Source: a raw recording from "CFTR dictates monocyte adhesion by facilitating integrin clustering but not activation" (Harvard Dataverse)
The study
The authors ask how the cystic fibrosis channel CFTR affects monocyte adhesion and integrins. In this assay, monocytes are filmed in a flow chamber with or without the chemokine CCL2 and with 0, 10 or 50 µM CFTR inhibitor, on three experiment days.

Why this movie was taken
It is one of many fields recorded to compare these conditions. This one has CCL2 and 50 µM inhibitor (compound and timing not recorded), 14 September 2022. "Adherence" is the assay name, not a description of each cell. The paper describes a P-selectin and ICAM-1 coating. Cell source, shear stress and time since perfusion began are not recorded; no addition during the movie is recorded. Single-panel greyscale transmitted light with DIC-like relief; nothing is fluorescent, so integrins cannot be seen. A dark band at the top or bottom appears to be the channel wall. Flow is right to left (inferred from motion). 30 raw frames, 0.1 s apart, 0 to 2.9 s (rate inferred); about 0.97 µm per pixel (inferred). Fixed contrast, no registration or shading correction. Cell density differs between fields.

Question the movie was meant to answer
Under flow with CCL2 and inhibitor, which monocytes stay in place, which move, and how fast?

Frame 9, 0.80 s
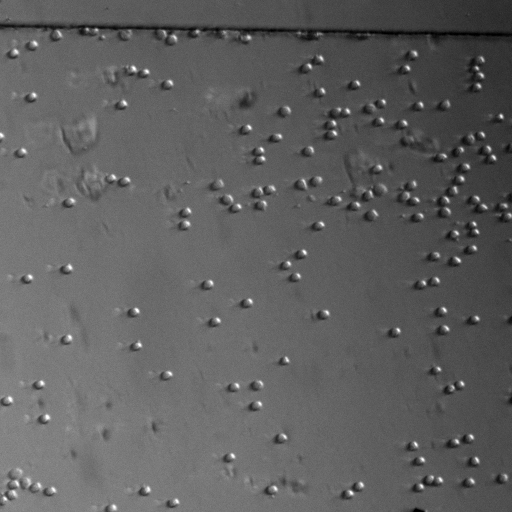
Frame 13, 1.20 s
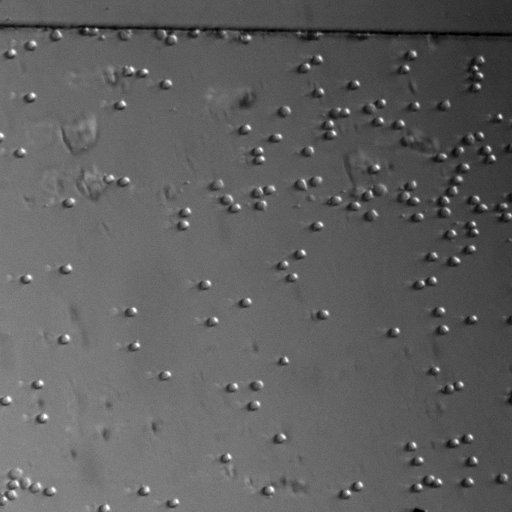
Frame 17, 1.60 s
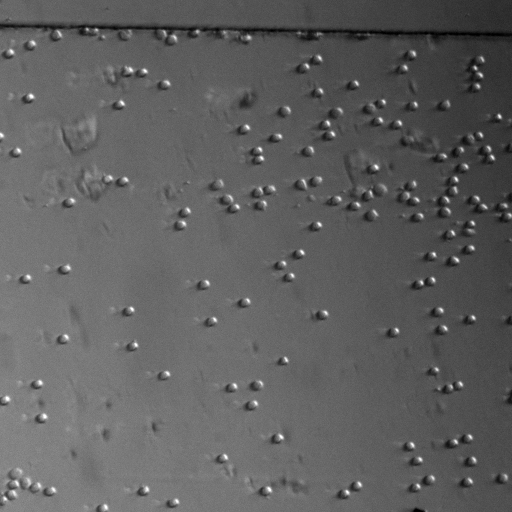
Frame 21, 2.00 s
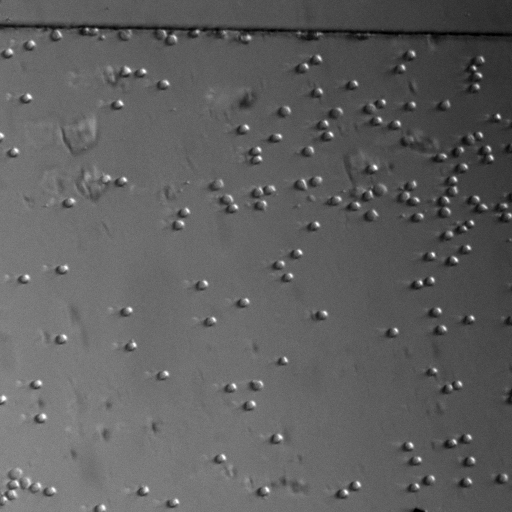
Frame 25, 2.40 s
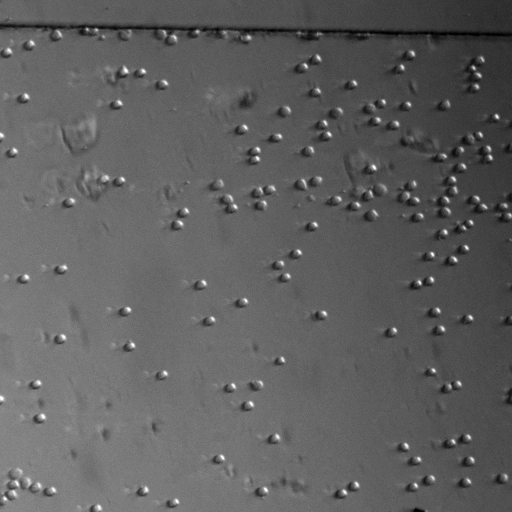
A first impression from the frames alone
Both detachments and one of the two large slips fall within about 0.3 s. One monocyte is swept off at 1.4 s, a second at about 1.5 s, and a third slips and smears at 1.5–1.7 s. Over the rest of the movie only one comparable failure is clear (2.0–2.1 s). The three cells lie in different places, so one cell cannot have knocked the others loose. A brief rise in flow, such as a pump pulse, would load all bonds at once and break the weakest. With so few events, chance is also plausible. If a pulse occurred, these losses report force and not spontaneous bond turnover.

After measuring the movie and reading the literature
Two cell losses coincide; no shared surge seen
In one film two monocytes are swept away within about 0.2 s and a third slips at nearly the same moment, but 76 other creeping cells show no shared speed-up then, so coincidence is a better reading than a surge in flow.

What could not be tested comes first: pump pressure is not recorded, creep speed could not be calibrated against flow, and the source paper could not be opened. So the cause of each loss is inferred.

Monocytes on an adhesive floor under flow creep slowly downstream and occasionally let go. The first reader saw two cells leave and a third slip within about 0.3 s, and asked whether a brief surge had pulled on all cells at once.

All three events are real. One cell vanishes between frames 14 and 15, its streak starting where it sat. A second fades in frame 16 and is gone in frame 17. A third blurs in frame 17 and reappears about 10 px on, past the neighbour it had touched. The claim of only one comparable failure elsewhere is too low: another cell slips twice.

A surge should move everyone. Of 76 creeping cells in this movie, the median step stays near 0.25 px per frame, about 2.5 µm/s at the inferred scale. The ratio of the event window to the rest is 1.02 (95% interval 0.91 to 1.14), and cells near each event are equally steady. Ranking each cell's steps shows no synchrony (P 0.94), though a 10% rise would have been detected; deleting one frame, which doubles one real step, is obvious. Free-cell streaks are not longer in the window, but there is only one cell at each time. Repeated frames and stage jumps are excluded. Averaging over each 0.1 s frame could hide a much shorter pulse, and a 2.9 s excerpt holds few events.

Is the timing surprising? Five events cluster this tightly in about 29% of random draws; counting the twice-slipping cell once gives 8 to 14%. None of five other movies shows significant clustering, with few events each. One measurement runs the other way: in three of those five, creepers do share some variation in speed, by drift or flow. Steady flow is therefore claimed for this movie only, and only as no detectable surge.

Both lost cells were upstream in touching pairs, against 11.8% of cells in this field. This was noticed afterwards, and 0 of 9 automatically listed losses in another field fit it; published flow measurements find lower drag on touching spheres. It is only a lead.

The nearest work opened models rolling adhesion with stochastic bond rupture under shear. It makes coincident losses unsurprising, and nothing new remains. These three events say nothing about CCL2 or CFTR.

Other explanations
1) Global pulse (about 5%): predicts a shared rise; none in 76 creepers, with about 10% detectable over the window. Not excluded: a pulse far shorter than 0.1 s, or creep that does not respond to flow. For it: 4-event cluster P of 0.08; shared variation in 3 of 5 other movies shows that common changes of some kind do occur (drift or flow not separated). 2) Neighbour contact loosens cells (about 30% as a contributor, compatible with chance timing): 2 of 2 lost cells were upstream in a touching pair and the slipping cell touched a neighbour; background in this field 11.8% and 28.8%. Against: noticed post hoc; in the automatic lists 0 of 9 losses in the crowded NA + 50 uM field have a downstream contact, and several listed contacts in other fields are hops. 3) A passing free cell loosened B (at most about 10%, B only): one crosses y 477-485 in frames 12-13, when B's creep goes from about 0.1 to 0.2 px per frame, but B stays until frame 16. C also speeds up from frame 14, before its slip, so such a speed-up may just precede release. 4) A hitting B or C: excluded by lane and direction. 5) Stage jump or splice: excluded.

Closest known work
PMC7013535 (opened at passages), nearest: a model of rolling adhesion with stochastic bond formation and rupture in shear flow. Same: adhesion is treated as stochastic, and detachment depends on shear rate. Differs: theory, catch bonds, no monocyte films or event timing. Nothing is left as new for the pulse or the coincidence. PMC3281875 (opened at passages): local flow around neighbouring cells; same: relative position alters local shear; differs: tumour cell and neutrophil pairs, and drag is lower for touching spheres, which speaks against contact simply raising drag. PMC13685610 (opened at passages): related monocyte study on actin and integrin clustering; passages read do not treat loss timing. PMC3656870 (abstract only): THP-1 arrest on VCAM-1; different ligand. Searches on pump fluctuation and cell-cell collision gave no direct match.

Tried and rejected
Wall-strip phase correlation gave a slow wander up to 0.34 px absent from static-feature tracks. First tracking put several points on a cell; replaced by a cell template, 141 cells. The tracker jumped from A to its neighbour, a false 7.4 px slip; that track was removed from creeper statistics. Automatic streak lists include residuals of moving cells; only clear streaks in the main movie were used. The automatic loss list missed B and includes hops, so contact was not tested formally. Steps divided by each cell's own mean gave no rise in the window (0.83-0.89, within the overall 0.74-0.93).

